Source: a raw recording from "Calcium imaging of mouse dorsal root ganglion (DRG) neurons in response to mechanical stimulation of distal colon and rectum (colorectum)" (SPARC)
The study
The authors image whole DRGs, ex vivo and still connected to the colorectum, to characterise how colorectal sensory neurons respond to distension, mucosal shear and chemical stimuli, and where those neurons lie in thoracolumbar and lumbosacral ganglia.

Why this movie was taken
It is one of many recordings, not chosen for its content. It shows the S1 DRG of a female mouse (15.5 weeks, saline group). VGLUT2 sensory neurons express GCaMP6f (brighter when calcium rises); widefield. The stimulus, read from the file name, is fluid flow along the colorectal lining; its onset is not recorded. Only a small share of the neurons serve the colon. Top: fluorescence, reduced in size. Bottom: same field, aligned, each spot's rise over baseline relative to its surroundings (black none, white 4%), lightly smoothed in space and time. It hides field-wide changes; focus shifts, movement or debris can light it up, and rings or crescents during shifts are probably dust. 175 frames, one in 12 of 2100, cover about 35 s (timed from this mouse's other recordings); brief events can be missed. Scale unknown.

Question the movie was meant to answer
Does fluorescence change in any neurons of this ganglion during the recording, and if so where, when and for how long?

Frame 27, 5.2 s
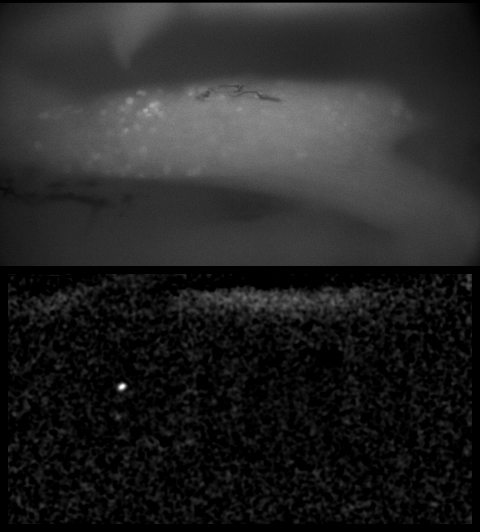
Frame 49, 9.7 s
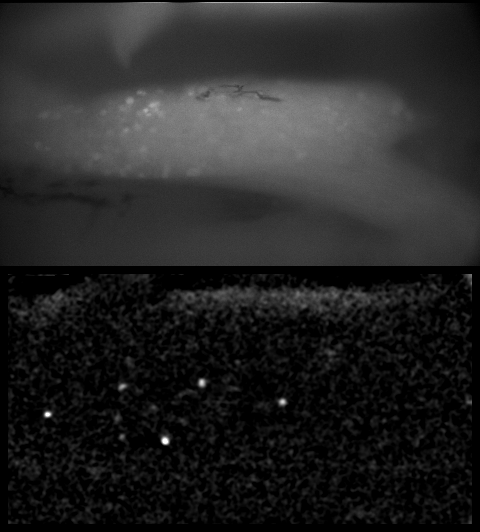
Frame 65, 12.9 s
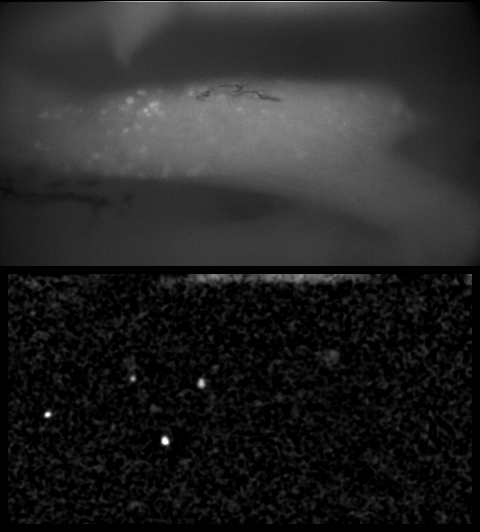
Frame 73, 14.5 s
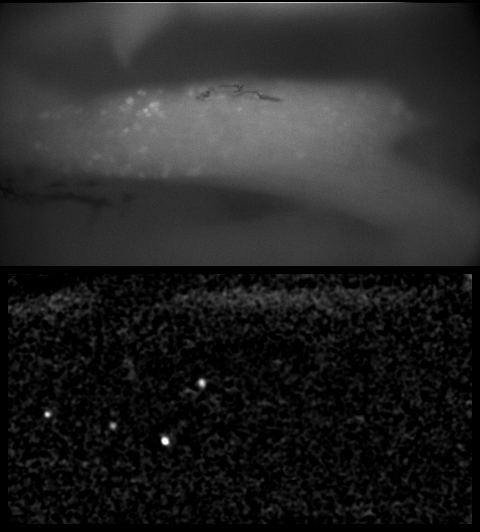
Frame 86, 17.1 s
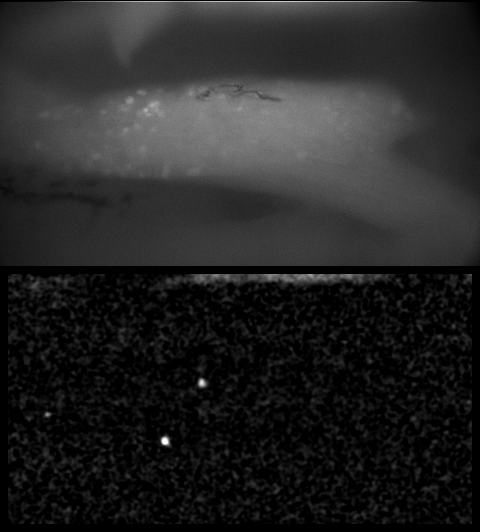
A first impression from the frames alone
Scattered neurons switch on about half a second after the ganglion is displaced and the remaining active cells switch off within about a second of its return. Seen: the tissue shifts at 5.2 s, four separated somata rise from 5.6-6.0 s, and the three still active fall from about 27.6 s, when the tissue returns. Established: GCaMP6f lags spiking by tenths of a second, and pulling or filling the gut can load afferent endings. Inference: one mechanical drive of about 22 s reaches these neurons, and the displacement may mark gut-wall or nerve loading rather than pure mucosal shear. A stimulus labelled as flow may therefore recruit stretch-sensitive afferents. Compact signals that lag the shift and climb over a second or more argue against movement alone.

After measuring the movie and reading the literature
Gut flow switches on stretch-responsive sensory neurons
When fluid flow apparently began in one mouse's rectum, four scattered nerve cells in a sacral ganglion switched on within about a second of the tissue shifting, and these cells also responded, one of them less reliably, to inflating the gut; a repeat flow trial gave only one weak response.

What went against the reading comes first. There is no pressure or flow record, so shear and wall load cannot be separated. In a second flow trial of the same ganglion only one of the four onset cells responded, weakly; my first report wrongly said none. My test for coupling to 4 s movement is too weak to count.

What is seen: four of four named neurons in this S1 ganglion switch on together. The tissue jumps about 2.5 reduced pixels between frames 26 and 27 and all four pass three baseline SDs at frame 30, 0.6 s later. They rise by 4.6-11%, whereas none of 91 bright control somata steps above 0.86%. Raw and registered traces agree. The lag and slow climb rule out simple movement, and one-in-twelve sampling cannot create plateaus lasting seconds. At the return, three active cells begin falling, with half-falls of 0.8-1.4 s and small tails in two, so the offset is slightly overstated.

The window is probably the stimulus: displacement starts and stops at the same frames in three S1 flow movies from two mice, and the methods describe program-controlled valves. In the second mouse four spots rise then, but one also fired earlier and only two pass a stricter detector. T12 shows no onsets.

The same cells answer distension. Far1 exceeds all 91 controls in 8 of 8 steps, mid in 7, end in 7, lower-edge in 5, far2 in none. The first reader's suspicion that flow recruits stretch-sensitive neurons is supported for these cells. Whether displacement or nerve loading is the drive is untested. For far1, mid and end, flow gives larger rises at about 2 pixels than any distension step at 3-6 pixels, which argues that displacement is not the sole scale. But the second flow trial, with half the shift, gave less response, which favours load; order effects and focus remain possible.

Neurons answering both stimuli are the muscular-mucosal class of the source paper, which also reports ganglion movement as an artefact. The nearest paper opened, Guo 2019, reports that class absent from S1. Far1 and mid here nearly or fully meet the response pattern, though not by the published criterion, so this is a lead in one ganglion. The next test is repeated flow at clamped pressure, before and after distension, in one focal plane.

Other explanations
1. Movement, focus or alignment artefact (about 3%). For: the shift coincides and lights dust crescents; baseline soma contrast of lower-edge differs between movies (1.046 vs 1.027-1.111), so its focus may differ. Against: 0.6 s lag, 1-3 s rise, raw and registered traces agree, 0 of 91 bright control somata step alike.
2. Wall stretch or pressure from flow, not shear (about 40%). For: all four onset cells show distension responses, three robustly; same direction of movement; weaker response in the trial with the smaller shift. Against: flow responses exceed those to larger distension displacement. Sensitisation (file numbers suggest distension first), focus and stimulus duration could explain that.
3. Pull on nerve or ganglion (about 8%). For: displacement co-occurs. Against: the second mouse shifted only ~0.25 px with onsets, but pixels are not comparable between mounts. Swing test: mid slope -0.27 (null SD 0.13) %/px, end 0.03 (0.28), lower-edge -0.09 (0.44), far1 -0.56 (0.54); this excludes neither weak coupling nor saturation.
4. Chance (about 3%). For: spontaneous firing is common; two spontaneous cells also fell in the lyr2 window (p 0.013), showing how easily this happens. Against: strict p 0.001 here plus repeated distension responses of the same cells.

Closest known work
PMC6513768 (opened, Guo 2019; nearest): same design, 791 afferents, 8.3% in S1. Same: neurons answering both flow and distension exist (in L6). Differs: it reports muscular-mucosal afferents ABSENT from S1; here far1 (8 of 8 steps) and mid (7 of 8) in one S1 answer both. Its criterion (3% rise within 200 ms, full resolution) was not applied here and most far1 step means are below 3%.
PMC7991386 (opened): same preparation, stimuli, motion and class; no test of displacement as a drive in the passages read.
PMC6288476 (opened, review): pelvic muscular/mucosal afferents respond to stretch and mucosal distortion.
PMC3791392 (abstract opening only): stretch-activated firing in colonic spinal endings.
LEFT AS NEW: a possible S1 exception and the flow-versus-distension size comparison, in one ganglion.

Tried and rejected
Withdrawn: my first report said lyr2 gave no response in the four cells; far1 responds weakly (1.02% vs control maximum 0.57%). 
Withdrawn as evidence: 'no cell follows the 4 s swings'. Adding artificial swings to the real traces, the test reaches p<0.05 only at 2-3% or more in mid, lower-edge (3% only) and far2, and never up to 4% in end and far1.
Weakened: nominal p 2e-5 and 6e-7 used a window chosen after the fact; the stricter detector gives 0.001 (main) and 0.008 (second mouse, 2 of 4), and 0.013 in lyr2 from two spontaneously active cells. Its tissue mask does not list 'end', and it finds few distension onsets in the window as expected (steps start later or are slow).
Displacement sign error in a check corrected; the lyr2 shift is in the same direction.
Selection: the four cells were picked for responding to flow, so their coincidence in this movie is partly selected; their distension test is independent.
Could processing produce it? Measurements use small pixel discs on the upper raw panel, not the display panel or a maximum projection (used only to find spots). Keeping 1 frame in 12 limits timing to 0.2 s and can miss or alias brief spikes, but not plateaus lasting seconds. Reduction mixes soma with out-of-focus light, so percentages are underestimates and differ with background; grey-level checks keep the order.

